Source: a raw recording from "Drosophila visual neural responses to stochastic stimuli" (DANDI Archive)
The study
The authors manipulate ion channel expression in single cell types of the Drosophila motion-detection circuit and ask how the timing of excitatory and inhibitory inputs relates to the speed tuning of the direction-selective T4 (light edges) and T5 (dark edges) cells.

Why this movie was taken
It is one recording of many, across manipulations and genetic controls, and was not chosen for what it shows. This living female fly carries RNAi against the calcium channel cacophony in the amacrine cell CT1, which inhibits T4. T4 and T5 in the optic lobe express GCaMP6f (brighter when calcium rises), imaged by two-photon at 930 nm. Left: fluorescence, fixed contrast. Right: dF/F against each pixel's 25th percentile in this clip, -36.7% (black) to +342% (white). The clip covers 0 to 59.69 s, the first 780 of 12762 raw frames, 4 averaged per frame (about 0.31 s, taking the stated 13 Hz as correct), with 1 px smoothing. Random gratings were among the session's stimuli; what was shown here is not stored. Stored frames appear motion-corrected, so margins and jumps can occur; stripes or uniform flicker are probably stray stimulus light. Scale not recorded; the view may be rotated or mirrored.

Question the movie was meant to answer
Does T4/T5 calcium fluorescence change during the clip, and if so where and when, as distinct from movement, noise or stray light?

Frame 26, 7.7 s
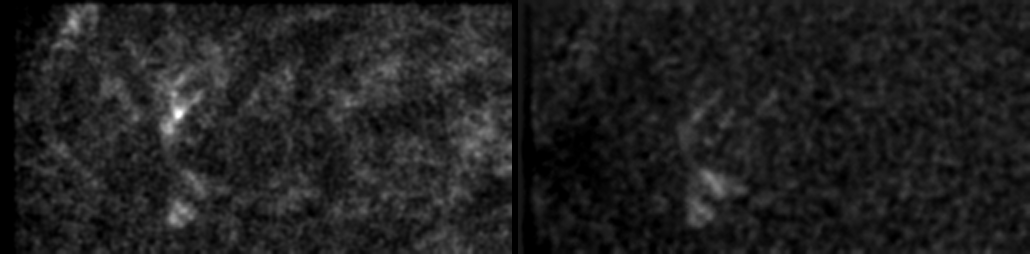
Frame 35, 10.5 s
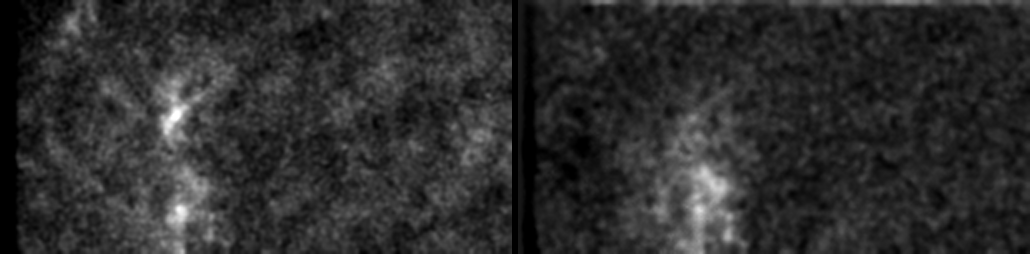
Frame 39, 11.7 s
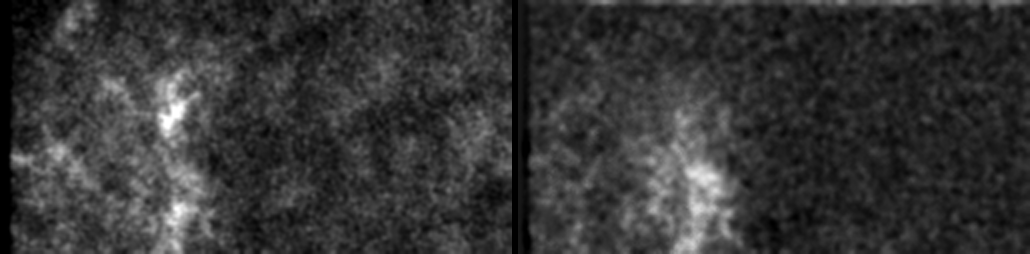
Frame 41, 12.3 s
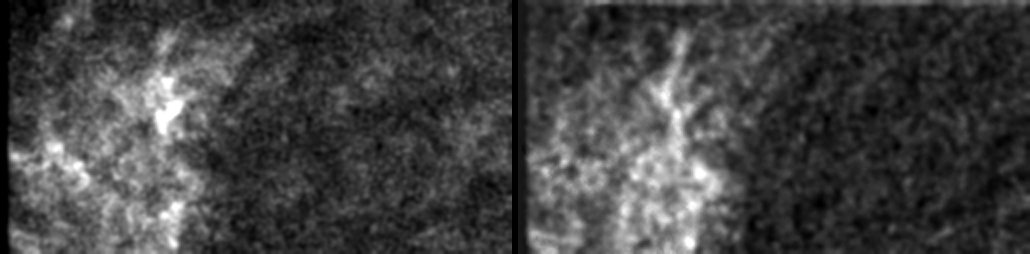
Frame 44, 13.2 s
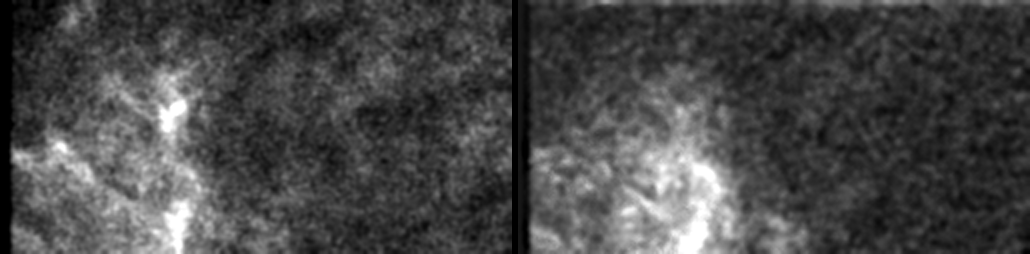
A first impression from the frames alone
Far neuropil reverses its order between the two strong waves, but the near territory starts in the same order both times. Seen: in the first wave the two-lobed region beside the boundary rises first (weakly from about 5 s, steeply from 9 s), the tissue toward the margin follows, and the margin strand joins last at 11.4-11.7 s. In the second wave the order is again two-lobed region (34.5 s), middle tissue (34.8-35.1 s), margin strand (35.7-36.0 s). The far neuropil does reverse: lower margin to far edge at 13.2-14.5 s, far edge to boundary at 32.9-34.5 s. Only the near peaks reverse, because the margin levels off before the 13.2 s two-lobed peak but peaks last in the second wave. Inference: one edge swept out and back over a single map should reverse near onsets too. The notes' simple reading therefore fits the far neuropil better than the near territory. The early ramp may be a separate response (large receptive fields, a screen onset, another stimulus), or near activity may always start at the boundary. Focus drift could also produce the slow first onset.

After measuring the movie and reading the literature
Mirror-image sweep plus a small early response
The main part of two strong activity waves in a fly's motion-detecting cells runs over the tissue in opposite orders, as expected if an edge crosses the screen one way and then back, while a weaker rise about two seconds earlier explains why the tissue near the boundary seemed to start in the same order both times.

T4 and T5 cells report local motion in neuropils that map visual space. An edge that crosses the screen and returns should draw a band of calcium forwards, then backwards. The first reader saw this in the far neuropil but found that the near territory started at the boundary both times.

By threshold timing the reader is right, and this counts against a simple mirror: near 25% and 50% crossings of the two waves correlate positively (+0.70, +0.49, 79 grid points). The reason is that the first near rise has two parts. A weak step travels from boundary to margin at 9.5-11 s; a steeper rise then travels from margin to boundary at 11.5-12.7 s and on into the far neuropil. The second wave runs the other way. The upper part of the near rise therefore reverses (-0.44 at 75%, -0.66 at 90%), though the steepest-rise value is only -0.32 without a chosen window. The far order reverses in every measure, on 13-15 grid points with shallow slopes. Over the whole field rho is -0.77, slope -1.02, and the two passage times sum to 46.84 s with an IQR of 0.18 s.

The main sweep reverses between 12 and 34 s in 6 of 6 flies, including the genetic control, and the 46 s wave repeats the 34 s direction in 6 of 6. The 24 s wave opposes the 34 s wave clearly in only 3 of 6, and barely exists in this fly. The darkest pixels brighten in the matching epochs in 5 of 6 flies. A moving-edge stimulus is inferred; its log is missing. Starting T4/T5 sessions with edges in four directions is established practice elsewhere.

The early step is larger than all 31 control windows in 4 of 6 flies, weak in one and absent in one, which suggests stimulus locking. Its outward order is seen in one fly only, coincides with a lateral shift (r -0.87 over 8 frames), and does not replicate. The 5-9 s ramp does not follow lateral shift, but near axial drift is untested.

Could processing produce this? Averaging four frames limits timing to 0.31 s, so sub-frame differences between neighbouring strips are uncertain, but each wave spans about 2 s. Smoothing inflates pixel counts. Frames realigned after large shifts lost 10% of pixels or more during one sweep in two other movies. The excerpt holds one pair of strong waves in this fly. A single optical plane cannot exclude axial movement. None of these would reverse a sweep at the same times in six flies.

The source paper could not be opened. Opposite retinotopic sweeps are ordinary; only the early step is unexplained.

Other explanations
1. Near territory has its own rule, always starting at the boundary: about 10%. For: 25% and 50% crossings, rho +0.70 and +0.49 over 79 points. Against: 75%, 90%, peaks and steepest rise reverse.

2. Early step in this fly is partly movement: about 25% for the step, under 3% for the sweeps. For: margin falls from 10 to 7 native px in frames 29-36 (to 2.5-5 px by 14 s), r -0.87 with the lobe (8 frames, both trending). Against: residual shift at most about 1 px after correction; similar transients in 3 other flies. Movement was not checked in those flies.

3. Axial drift makes the 5-9 s ramp: about 20%. For: near structure less stable (epoch r 0.73-0.94 against split-half 0.95-0.97), which activity could also cause. Against: far structure matches (0.95, split-half 0.93); lateral shift does not follow the ramp (r -0.09). The deciding test, a calcium-insensitive channel, cannot be run.

4. Stray light makes the waves: under 2%. It is broad; strip times barely move with or without its subtraction.

5. Spontaneous wave or CT1 effect: under 2%. Same 12/34 s reversal in 6 of 6 flies of three genotypes.

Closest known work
Nearest opened: PMC13211874 (passages). Same: T4/T5 recordings always began with ON and OFF edges in four directions for ROI selection. Differs: another laboratory, 20 deg/s, no wave-order map in the passages read.

PMC10522332 (passages). Same: T4/T5 ROIs sorted by light versus dark edges; three screens over 270 degrees. Differs: rotation behaviour; its filters are said to prevent stimulus leak.

PMC6797552 (passages). Same: retinotopy in medulla, lobula and lobula plate, antero-posterior axis inverted between medulla and lobula. Differs: anatomy only.

PMC5047565 (passages). Same: two-photon maps of T4/T5 terminals by motion direction. Differs: gratings, no travelling edge.

PMC8371135 (passages): little relevant.

Left as new: only the unexplained early near step, not shown to be biological.

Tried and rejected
- Threshold onsets as a test of reversal: they mix the early step and the main sweep, giving positive near rho. Kept as evidence against, not discarded.
- Window choice: near steepest-rise rho is -0.32 (24-50 and 28-50), -0.43 (32-50), -0.49 (36-50), -0.54 (38-50). The sign holds, the size depends on the window.
- First wave-12 maps in rec_15983058 and rec_15983355 were weak (-0.24, -0.31); filling lost regions and a stricter threshold gave -0.52 and -0.55.
- Early step versus wave 34 was positive in this fly (+0.64) but +0.14 to +0.40 in four flies and -0.10 in rec_15982247: no replication of its order.
- A mirrored late response at 36-38 s: 0.8% of pixels in this fly, not shown.
- An earlier statement that wave 24 reverses in all flies was too wide and is withdrawn.
- Not runnable: raw 13 Hz frames, stimulus log, receptive fields, second channel.

